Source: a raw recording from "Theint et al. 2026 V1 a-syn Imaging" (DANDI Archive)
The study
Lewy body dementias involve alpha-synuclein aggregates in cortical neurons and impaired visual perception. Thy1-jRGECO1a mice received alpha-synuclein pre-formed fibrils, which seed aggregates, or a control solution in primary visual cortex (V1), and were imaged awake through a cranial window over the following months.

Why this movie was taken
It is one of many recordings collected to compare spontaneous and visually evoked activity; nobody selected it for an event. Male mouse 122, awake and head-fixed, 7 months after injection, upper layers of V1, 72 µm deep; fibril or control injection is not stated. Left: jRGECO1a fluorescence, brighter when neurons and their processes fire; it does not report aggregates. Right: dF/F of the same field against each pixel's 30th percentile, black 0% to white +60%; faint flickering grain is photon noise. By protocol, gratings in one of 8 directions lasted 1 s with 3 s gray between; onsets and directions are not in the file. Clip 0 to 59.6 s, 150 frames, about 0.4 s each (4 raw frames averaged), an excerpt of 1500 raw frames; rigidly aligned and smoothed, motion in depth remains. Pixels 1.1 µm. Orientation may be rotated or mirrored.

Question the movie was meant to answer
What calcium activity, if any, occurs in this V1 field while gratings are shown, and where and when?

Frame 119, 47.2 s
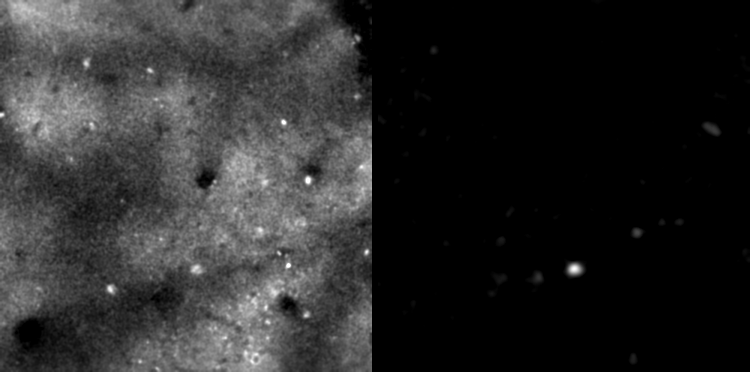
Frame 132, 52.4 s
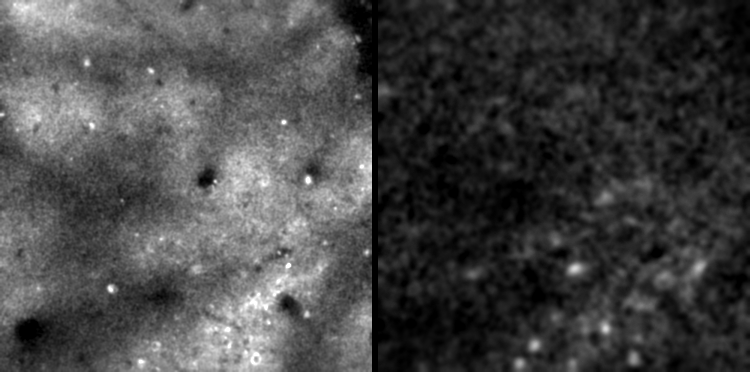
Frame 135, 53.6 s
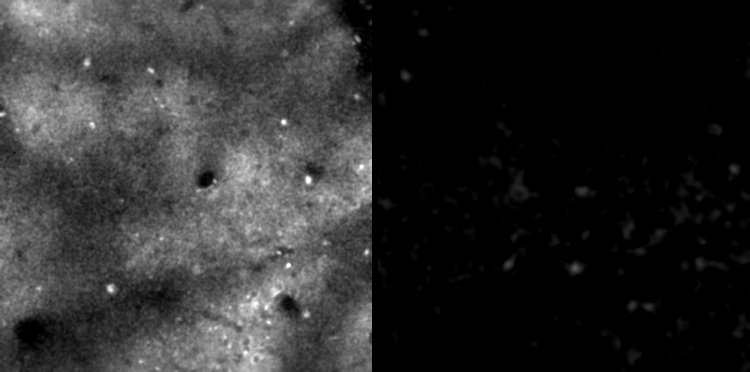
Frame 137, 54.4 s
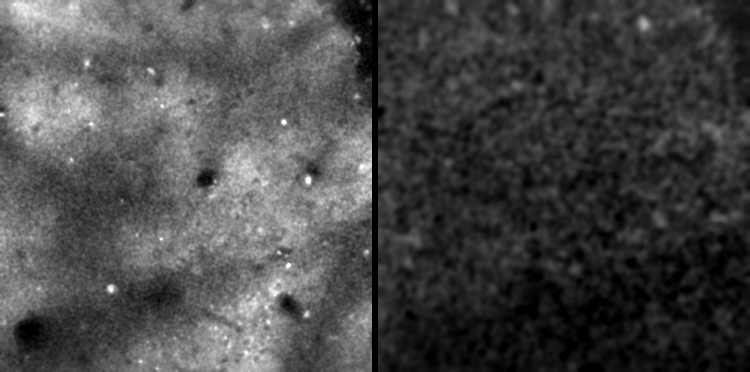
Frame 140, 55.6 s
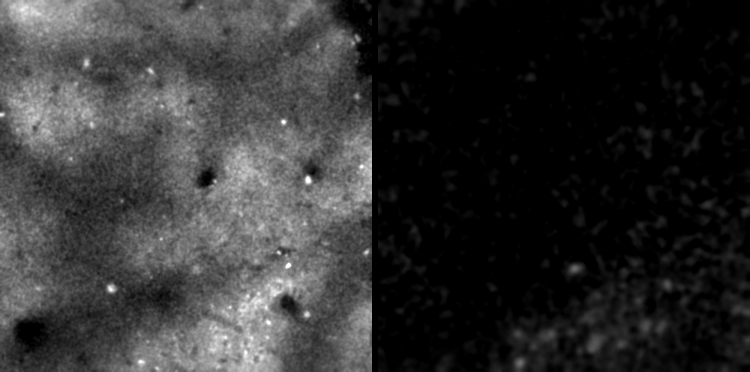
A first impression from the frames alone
A cell with one strong earlier peak enters a 12 s epoch of repeated bursts partly in step with the 4 s cycle. The cell peaks at 15.2 s and is not reported strong again until 47.2 s. It then recurs through the end (47.2, about 51, 52.4, 54.8, 57.6 and 58.8 s) and is detectable in the sampled frames at 47.6, 50.8, 53.6, 55.6 and 59.6 s. The peaks at 15.2, 47.2, 51, 54.8 and 58.8 s share one phase of the cycle; those at 52.4 and 57.6 s do not. After 47.2 s it decays smoothly in a uniformly dim field, so spiking is likely. A switch from near silence to bursting suggests a change in gain, as with arousal, adaptation or abnormal excitability, on top of a possible visual drive.

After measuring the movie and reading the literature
One brain cell fires in a late cluster
In a mouse watching moving stripes, one neuron out of 26 measured in this movie fired a few times in 47 seconds and then seven times in the last 12, a cluster that chance and ordinary variability can explain and that gives no sign of disease.

What cannot be tested comes first: the cause. Grating onsets and directions, pupil, treadmill and injection group are not available, and the test of clustering that I added came out mostly against a special epoch.

What is seen: 1 of 26 ROIs in this movie, a small soma, fires in a dense run at the end. It peaks at 0.52 dF/F at 15.2 s and then seven times between 47.2 and 58.8 s, up to 0.67, with noise near 0.03. The first reader's times are right; 'near silence' before is too strong, as smaller transients occur at 4.8, 13.6 and about 31.4 s. These are calcium transients: they rise and fall within about a second, are confined to the soma, and return to baseline from 48.4 to 50 s.

The reader's refuter, a focus shift at 47 s, is not supported, but there is something on its side. Structure falls very slightly late, and this cell is the most negatively related of 26 ROIs. Yet equally low frames are silent and the predicted effect is about 0.03 dF/F. Small movement during bursts remains possible.

A visual contribution is likely. The cell locks to 4 s (p = 0.003) and not to other periods, also after subtraction of its surround. Against this, there is no locking before 44 s alone, no common phase in its unweighted peaks, and 4 of 16 surrounding spots carry the rhythm too.

A switch in gain is not established. No other ROI changes. The clustering has p between 0.004 and 0.11 depending on the peak threshold, and across six movies 3 of 67 cells reach p < 0.05, which is what chance gives. Four of 51 other active cells are at least as concentrated in time. For the switch, the cell has the most active frames in 12.8 s of 190 ROIs. Five late peaks had no counterpart 32 s earlier, which would argue for changing gain only if directions repeat in a fixed order, and that is weakly supported.

The excerpt stops in the middle of the epoch, so its length is unknown. Trial-to-trial variability of single cortical neurons in awake mice is well known (nearest opened paper), and no disease reading is possible. The source paper could not be opened. I rate this a real but ordinary example of one neuron's variable firing. The raw frames that follow, with stimulus and behaviour records, would decide.

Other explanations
(1) State-dependent or cell-specific gain change (movement, arousal): about 12%. For: densest epoch of 190; late structure correlation is slightly lower and the cell's signal tracks it (-0.50 late), which could be movement. Five late peaks (50.8-58.8 s) had nothing 32 s (8 trials) earlier (-0.06 to 0.03), while 47.2 s did (0.53 at 15.2 s); this matters only if directions repeat in fixed order, for which the evidence is weak: population correlation at 32 s is raised in 3 of 6 movies and the cell's own is 0.08. Against: no other ROI or population change. (2) Focus drift (the reader's refuter): about 5%. For: structure correlation falls late (0.8343 to 0.8318), the cell is the most negatively related of 26 ROIs (-0.32), and 8 of the 15 lowest-structure frames are late. Against: equally low frames 45, 55, 65, 83 are silent, predicted effect about 0.03 dF/F, shifts at most 0.4 px, local change 11.7 sd at the cell against 2.2 elsewhere; quiet baseline after 47 s unchanged. (3) Pathological excitability: about 3%; no aggregate label and no group identity.

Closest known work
Nearest opened: PMC10956720 (passages): individual cortical neurons vary strongly from trial to trial in awake mice, with gratings and gray screen. Same kind of variability; it reports population statistics, not one cell's epoch. What is left as new is one example, nothing in principle. PMC7092962 (passages): about half of superficial L2/3 V1 neurons respond to gratings; same area and stimulus, but 150 µm and deeper, and no epochs in the passages read. PMC8376248 (passages): the set of active L2/3 V1 neurons differs between sessions 5 min apart and some follow locomotion; longer scale. PMC5289925 (passages): cell-specific locomotion modulation; untestable here. PMC6181368 (passages): Thy1-jRGECO1a V1 cells respond to gratings, half-decay 0.11-0.18 s; no conflict with the decay here, blurred by 0.4 s frames. PMC8643497 (passages): fibril-seeded mice have raised spontaneous L2/3 activity in somatosensory cortex; other area, group unknown here. PMC11733020 (abstract only): hyperexcitable aggregate-bearing motor cortex neurons; no aggregates visible here.

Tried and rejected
Display or normalisation artefact: peaks are in uncorrected signal and ratio. Repeated frames: none. Additive light leak: whole-field swing is mostly proportional to brightness, about 15%. Field-wide event: population flat. Focus drift and lateral motion: too small, though not absent. Correlated neighbours: best 0.21. Locking as spread of the field rhythm: non-ROI spots lock at 7-18% at 4 s against 0-13% at 3.6 and 4.4 s, below the 15-45% of cells; in one movie (other5) 12% against 15% hardly differs. A first locking run failed and was repeated. Excerpt and averaging: the clip is raw frames 658-1257 of 1500, so the epoch is cut and about 24 s that follow, and 66 s before, are unseen; a cluster at the edge can be produced by where the excerpt ends. Averaging 4 frames blurs but cannot create transients.

